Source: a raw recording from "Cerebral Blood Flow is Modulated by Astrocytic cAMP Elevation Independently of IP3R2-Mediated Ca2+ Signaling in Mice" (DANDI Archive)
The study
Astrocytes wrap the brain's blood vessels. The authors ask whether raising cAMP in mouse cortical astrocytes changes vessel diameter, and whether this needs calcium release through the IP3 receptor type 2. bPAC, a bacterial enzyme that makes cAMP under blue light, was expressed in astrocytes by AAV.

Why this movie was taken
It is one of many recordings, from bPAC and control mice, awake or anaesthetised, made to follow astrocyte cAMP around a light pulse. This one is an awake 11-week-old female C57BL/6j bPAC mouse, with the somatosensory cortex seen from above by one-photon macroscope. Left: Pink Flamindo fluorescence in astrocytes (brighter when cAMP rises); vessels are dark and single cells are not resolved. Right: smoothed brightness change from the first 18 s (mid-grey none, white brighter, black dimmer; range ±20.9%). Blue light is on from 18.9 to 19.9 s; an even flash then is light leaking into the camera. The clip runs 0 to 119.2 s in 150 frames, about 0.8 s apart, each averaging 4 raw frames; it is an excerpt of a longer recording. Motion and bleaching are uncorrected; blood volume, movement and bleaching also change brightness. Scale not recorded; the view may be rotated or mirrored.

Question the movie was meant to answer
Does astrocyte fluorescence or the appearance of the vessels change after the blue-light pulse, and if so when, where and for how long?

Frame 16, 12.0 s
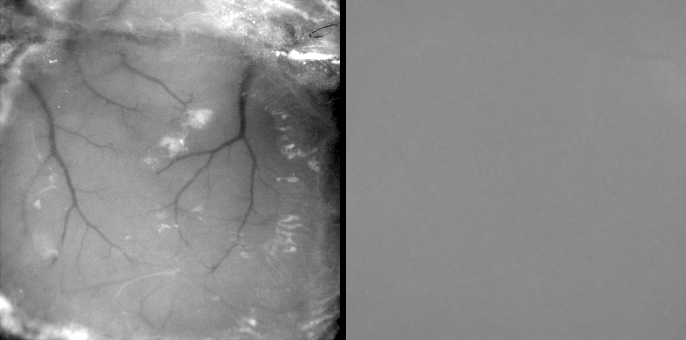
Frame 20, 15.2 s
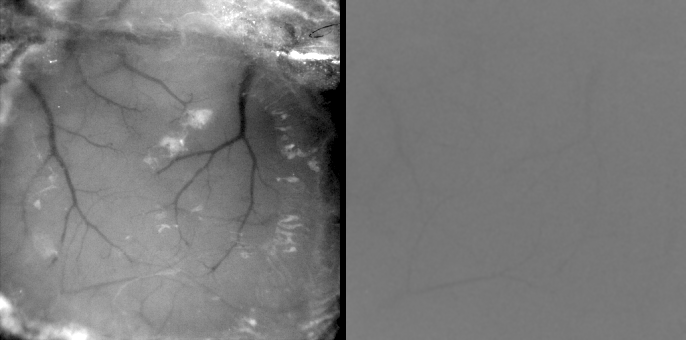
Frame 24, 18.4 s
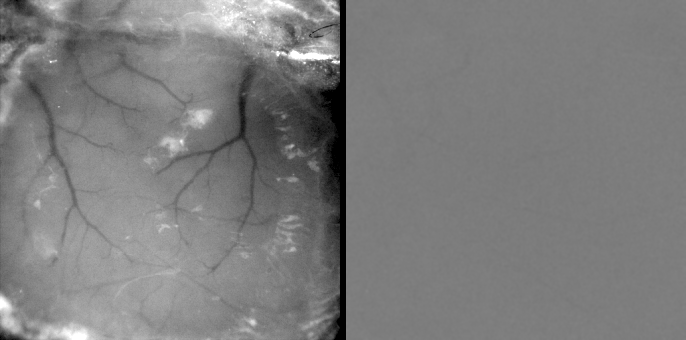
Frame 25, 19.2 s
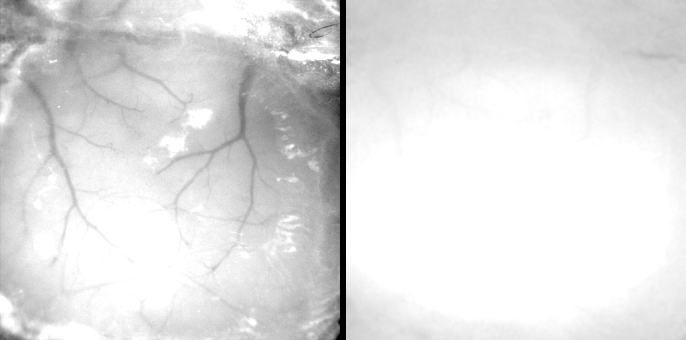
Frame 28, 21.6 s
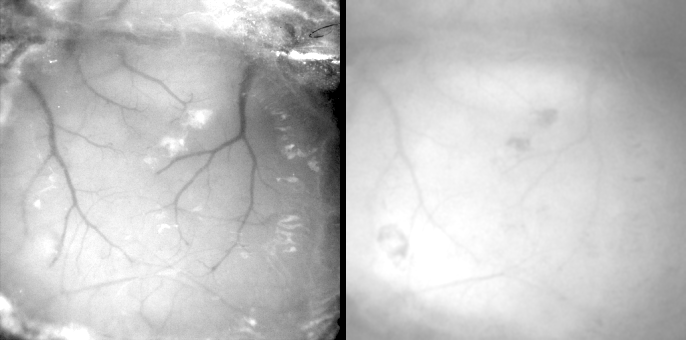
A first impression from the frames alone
Surface vessels darken together within about 3 s of light onset, then clear while the astrocyte signal stays high. Seen: both vessel trees stand out dark at 21.6 s and are faint by 23.2 s. The notes put the maximum at 22.4 s, about 2% below the flanks and three times the largest pre-light dip. Pink Flamindo stays strongly raised throughout. Inference: a brief rise in blood volume, tied to light onset or to the fast cAMP rise rather than to its level. A lower fractional response over vessels cannot be the whole cause, because trunk contrast vanishes while the tissue is still near its maximum. Alternatives are arousal by the flash, a focus shift, or direct blue-light dilation, known in mice without light-sensitive proteins. No width change was measurable.

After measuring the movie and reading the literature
One brief vessel darkening after light, not repeated
In one of four awake bPAC recordings, the large, probably venous, surface vessels darkened for about two seconds just after a blue-light pulse, in the same pattern as the swings seen without light, so a startle or spontaneous blood-volume swing fits better than an effect of astrocyte cAMP, though the cause was not tested.

The darkening is real but was clear in only one of four awake bPAC recordings, and its cause was not tested: no pupil, movement or two-colour haemoglobin record exists in these movies.

After the one-second blue pulse both large vessel trees lose brightness relative to the tissue beside them, reach -1.6% at 22.4 s, and are nearly back by 24.0 s, while the astrocyte signal remains well above baseline. This is about three times the largest pre-light dip and the most extreme dip-and-clear in the movie. Movement, clipping, light leak and defocus do not explain it. Averaging four raw frames blurs timing but cannot make a dip spanning three frames. The left tree begins slightly earlier, so 'together' is approximate.

Some loss is expected from optics. Light over a vessel holds less sensor fluorescence, so vessels look darker when tissue brightens; the same mouse under ketamine-xylazine shows this cleanly. Scaled from that movie, it accounts for about 0.65% and leaves about 0.9%. This correction fits the awake movie imperfectly: from 24 s the corrected trunks lie above baseline, so the veins may brighten afterwards or the awake slope may be smaller.

The event does not clearly repeat: 0 of 4 testable other movies. The same mouse's next awake trial gives p 0.16, the other bPAC mice 0.056 and 0.56, the single control 0.78; with latency left free, 0.35, 0.20, 0.08 and 1.0. Two bPAC movies lean weakly the same way, which keeps a bPAC effect possible.

The best reading, about 70%, is a blood-volume or venous-oxygenation swing of the awake animal, evoked by the flash or coincident. The spatial pattern matches spontaneous swings (r 0.87-0.91 near vessels, 0.68-0.73 inside them) at 1.5-1.7 times their mean size, and the trees darken and brighten before the light too. Against it stand the event's size, its timing, and a weak pre-light link between tissue and vessels (r 0.23). That the trunks are veins is inferred from their course.

The nearest paper opened is PMC10487464, where blue LED in awake control mice widened arterioles transiently, attributed to startle. What is left as new is one trial of probable venous darkening. Direct photodilation is known but spared veins. The source paper could not be found, so whether it reports this is unknown. Many aligned trials in bPAC and control mice with behaviour records would decide.

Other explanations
Fast bPAC/cAMP-driven vascular response: about 14%. For: follows light; 238 and 242 lean the same way, the single control does not. Against: no clear repeat in the same mouse; clears while tissue stays high; same spatial pattern as swings without light.
Direct blue-light arteriole dilation (PMC5290324): about 8%. For: known under ketamine-xylazine in naive mice. Against: veins were unaffected there; nothing similar in the one control or in 310; dose not recorded.
Optical dilution alone: about 5% for the transient. For: predicts a pulse-locked loss of about 0.65%. Against: contrast recovers while tissue is at or above its 22.4 s level.
Focus shift, movement or leak: about 3%. Against: shift at most 0.06 px, no defocus term, specks do not follow, leak over. For: only about 116 speck pixels could be tested.
Venous deoxygenation versus volume cannot be separated with one colour; both are forms of the main reading. That the trunks are veins is inferred from their course; no arterial label.

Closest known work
PMC10487464 (passages opened): nearest. Blue LED on the thinned skull of awake mice gave a transient arteriole widening lasting 10 s in Opto-alpha1AR mice (14.5%) and similarly in controls (17.9%), attributed to startle at seeing the light; the authors could not exclude a direct light effect. Same: awake, macroscope, thinned skull, seconds after blue light. Different: labelled plasma, arterioles, diameter, 3 s light, no bPAC. Left as new: only a single-trial darkening of probable veins seen through an astrocyte cAMP indicator.
PMC5290324 (opened): blue light dilates arterioles in naive ketamine-xylazine mice; veins unaffected. Different: anaesthetised, fibre light trains, arteries.
PMC11931294 (passages opened): locomotion gives an early haemoglobin decrease in large draining veins of awake mice, then increases in pial vessels. Same: behaviour-linked, within seconds, veins. Different: first sign opposite in the draining vein, no light.
PMC6981284 (passages opened): air puffs gave no significant astrocyte Pink Flamindo rise, so startle need not show in the cAMP signal.
PMC8802326 and PMC4922613 (not opened, abstracts): fidgeting, arousal and global vascular fluctuations in awake mice.

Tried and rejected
A slow model with free dilution slope and linear drift was rejected for the main movie: its slope was near zero (0.003), which may reflect collinearity with drift, but equally counts against applying the dilution correction here; the same mouse's anaesthetised slopes were used instead. The automatic ridge mask was rejected for the control, where it caught bright specks, and replaced by traced paths. A faint lower vessel, possibly an artery, loses contrast later and for longer in the main movie (about -0.5 to -0.9% at 28-46 s), but its depth is only 1.4% and its pre-light swings reach -0.84%, so nothing was claimed.

